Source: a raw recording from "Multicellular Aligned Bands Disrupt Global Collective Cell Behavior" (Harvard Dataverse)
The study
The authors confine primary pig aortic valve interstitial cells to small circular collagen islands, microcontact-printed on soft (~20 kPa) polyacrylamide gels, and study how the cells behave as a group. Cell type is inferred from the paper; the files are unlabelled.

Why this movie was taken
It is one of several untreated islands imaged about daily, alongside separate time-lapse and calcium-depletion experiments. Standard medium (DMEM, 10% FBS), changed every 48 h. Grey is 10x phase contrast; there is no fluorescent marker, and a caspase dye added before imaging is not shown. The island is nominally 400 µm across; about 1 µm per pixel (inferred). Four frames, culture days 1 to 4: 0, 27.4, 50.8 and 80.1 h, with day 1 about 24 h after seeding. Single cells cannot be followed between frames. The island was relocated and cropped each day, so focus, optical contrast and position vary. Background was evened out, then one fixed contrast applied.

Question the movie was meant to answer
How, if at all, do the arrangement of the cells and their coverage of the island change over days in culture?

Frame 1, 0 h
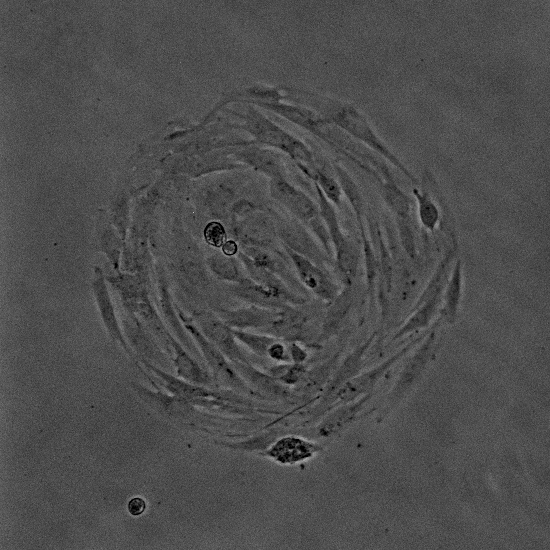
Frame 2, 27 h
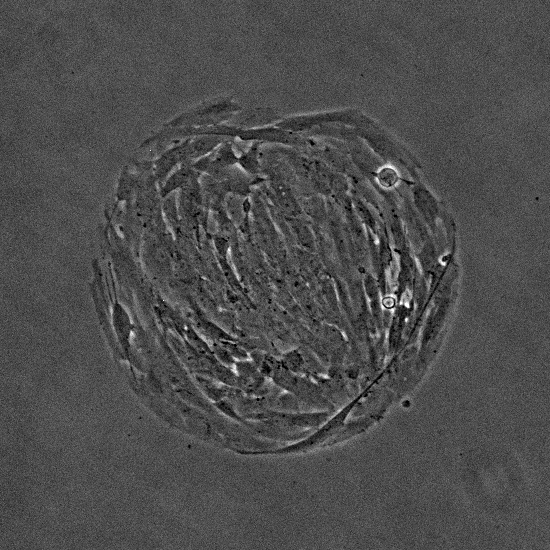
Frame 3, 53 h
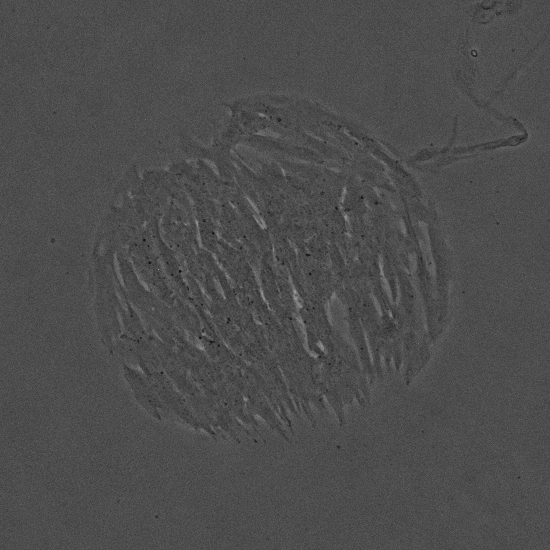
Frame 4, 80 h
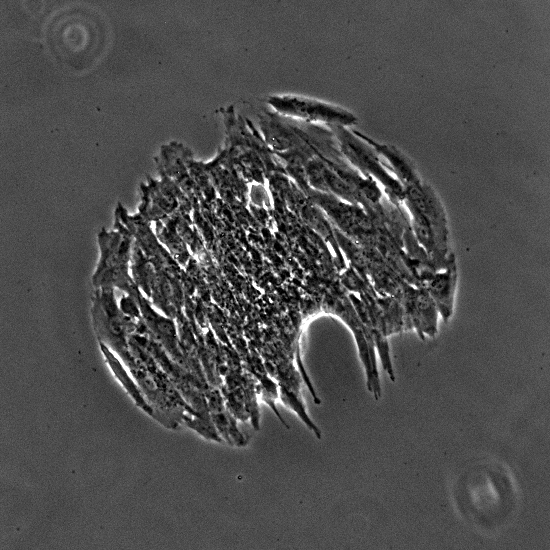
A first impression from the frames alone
Circumferential order gives way to one axis, and the rim seems to lose its tangential anchoring only at two opposite arcs. Seen: wrapping cells surround a less ordered centre at 0 h. At 27 h a straight oblique core sits inside a curved rim, with angular, disordered patches near the axis ends. At the third visit the oblique order runs to the margin at both ends. Established: a disc with tangential alignment all round must contain a net +1 defect charge, often as two +1/2 defects. Inference: the sheet may escape this constraint by breaking tangential anchoring at two arcs, as if each defect left through the rim. Whether rim cells turned, were pulled inward or detached is hidden by the 23 h gap, and this order of events is the informative part.

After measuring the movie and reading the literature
Ring-shaped cell order breaks at two opposite edges
On one round patch, heart-valve cells first wrapped around the edge with two misfit points inside; a day later nearly all pointed one way, and the wrapped edge was lost at the two ends of that direction, but three other patches did not repeat the whole sequence.

What cannot be shown comes first. The event falls in a 23 h gap, so whether defects reached the rim before the margin let go is untested. The check that would make this general, whether area is lost nearest the earlier defects in other islands, came out negative: 0 of 2 testable. The claim is therefore about one island.

Elongated cells tend to wrap along a round edge. Geometry then forces a misfit inside, usually two comet-like points (+1/2 defects). The first reader proposed that this island escapes by giving up its wrapped edge at two opposite arcs. As a description, the pixels support it. Along contours inside the real margin the director field carries charge +1 at 0 h (12 of 12 settings) and 27 h (11 of 12), and none at 51 h in 8 of 12; the other four give +1/2, so one defect may linger at the upper-left margin. Frame 3 is faint, but frame 2 degraded in contrast keeps +1 in nine of nine runs.

At 27 h two +1/2 defects sit at 0.64R and about 0.73R, near the published 0.669R equilibrium: an ordinary state. Core alignment had by then risen from 0.61 to 0.88. At 51 h order is reversed relative to the margin at 30-90 and 210-270 degrees and mostly tangential elsewhere, and the margin has moved in by roughly 14-31 px at those arcs. Non-tangential arcs at the axis ends are required by geometry; the local retreat is the added fact, and its statistical link to the defects is only suggestive (rank p 0.008-0.13).

The mechanism, each defect leaving through the rim, is partly supported. A symmetric fit moves from 0.40R to 0.65R to the edge, but the upper-left defect hardly moved by 27 h. Contractile myoblast defects drift tail-ward, here inward. I favour, as inference, an aligned contractile band turning or pulling off the rim strip at its ends.

Other islands limit this. 2-2 follows the same fitted sequence yet keeps +1 just inside its rim to 80 h and had lost 0.5% of its area by 51 h, so axial order does not require margin loss. 29-1 still reads +1/2 at 51 h. The full sequence repeats in 0 of 3.

The source paper could not be opened; its title already says aligned bands disrupt global behaviour. Nearest opened work is the two-defect disc and circumferential-to-radial fibroblasts. The finding is real in this island but largely restates known banding in nematic terms.

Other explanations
1. Defects leave by elastic or active motion, with retreat secondary. For: symmetric-fit r0 0.40, 0.65, edge; 2-2 reaches an edge fit with almost no area loss. Against: upper-left defect static to 27 h; contractile myoblast defects move tail-ward, here inward (inference). 0.3.
2. Margin detaches first, exposing an already aligned core. For: 20-31 px retreat at these arcs. Against: core S was 0.88 before retreat. Not excluded as the step that removed the charge. 0.15.
3. Radial reorientation all round, as in REF cells. Against: in frame 3 most flank sectors stay 0.5-0.97 tangential. 0.05.
4. Imaging, crop, projection. Rotation cannot change charge; low contrast tested 9/9 negative; frame 3 field re-measured from the real margin gives the same result. Background flattening and cropping act too smoothly to create two arcs. Phase contrast projects overlapping layers, so tangential cells hidden under or over the band are possible. 0.05.
5. Printing fault: frame 2 filled 98.5% of the circle; debris strand meets the rim near 315 deg. 0.03.
6. Geometry alone: if one axis reaches the edge, non-tangential arcs must lie at its ends, so arc-defect agreement is not independent evidence. True.

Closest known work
Nearest opened: PMC8767198, which reports Duclos et al. 2017 (not opened): spindle cells in a disc with tangential edge hold two +1/2 defects, equilibrium 0.669R. Same: the 27 h state. Differs: edge stays anchored. Left as new: only the later loss of edge alignment at two arcs, in one island.
- PMC8478414 (opened): REF fibroblasts on 344 um discs go from circumferential at 24 h to radial at 48 h, and retract on soft substrates. Differs: all round the rim, compact cells.
- PMC13469578 (opened): simulation, separating +1/2 defects strain and open holes. Differs: epithelium model, interior holes.
- PMC13594122 (opened): contractile myoblast +1/2 defects move tail-ward; unconfined.
- PMC5789434 (opened): half-charges gather near the boundary leaving a uniform core; passive theory.
- PMC10019763 (opened): contractile myoblast defects and bilayering.
- PMC10334361 (source, not openable): title covers aligned bands disrupting collective order.

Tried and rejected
- 'Defects predict where the margin fails' as a general claim: rejected after a check (0 of 2 testable islands; visual impressions of a cleft in 24-1 and gaps in 29-1 did not survive a rotation null. 24-1 was not registered between visits, so its test is weak).
- p=0.02 as firm evidence: softened to rank p 0.008-0.13.
- Fine-scale defect counts (sigma 10-12): unstable pairs; net winding and a two-defect fit used instead.
- Frame 4 winding: disturbed by the open bay and halo.
- Two-defect fit in 29-1: poor (0.65-0.71), asymmetric pair.
- Raw edge radius: off-centre; refitted with fixed radius, where one bin (-50 px at 315 deg) is the debris strand.
- Searches for a preprint and for defect-linked edge loss found nothing closer.

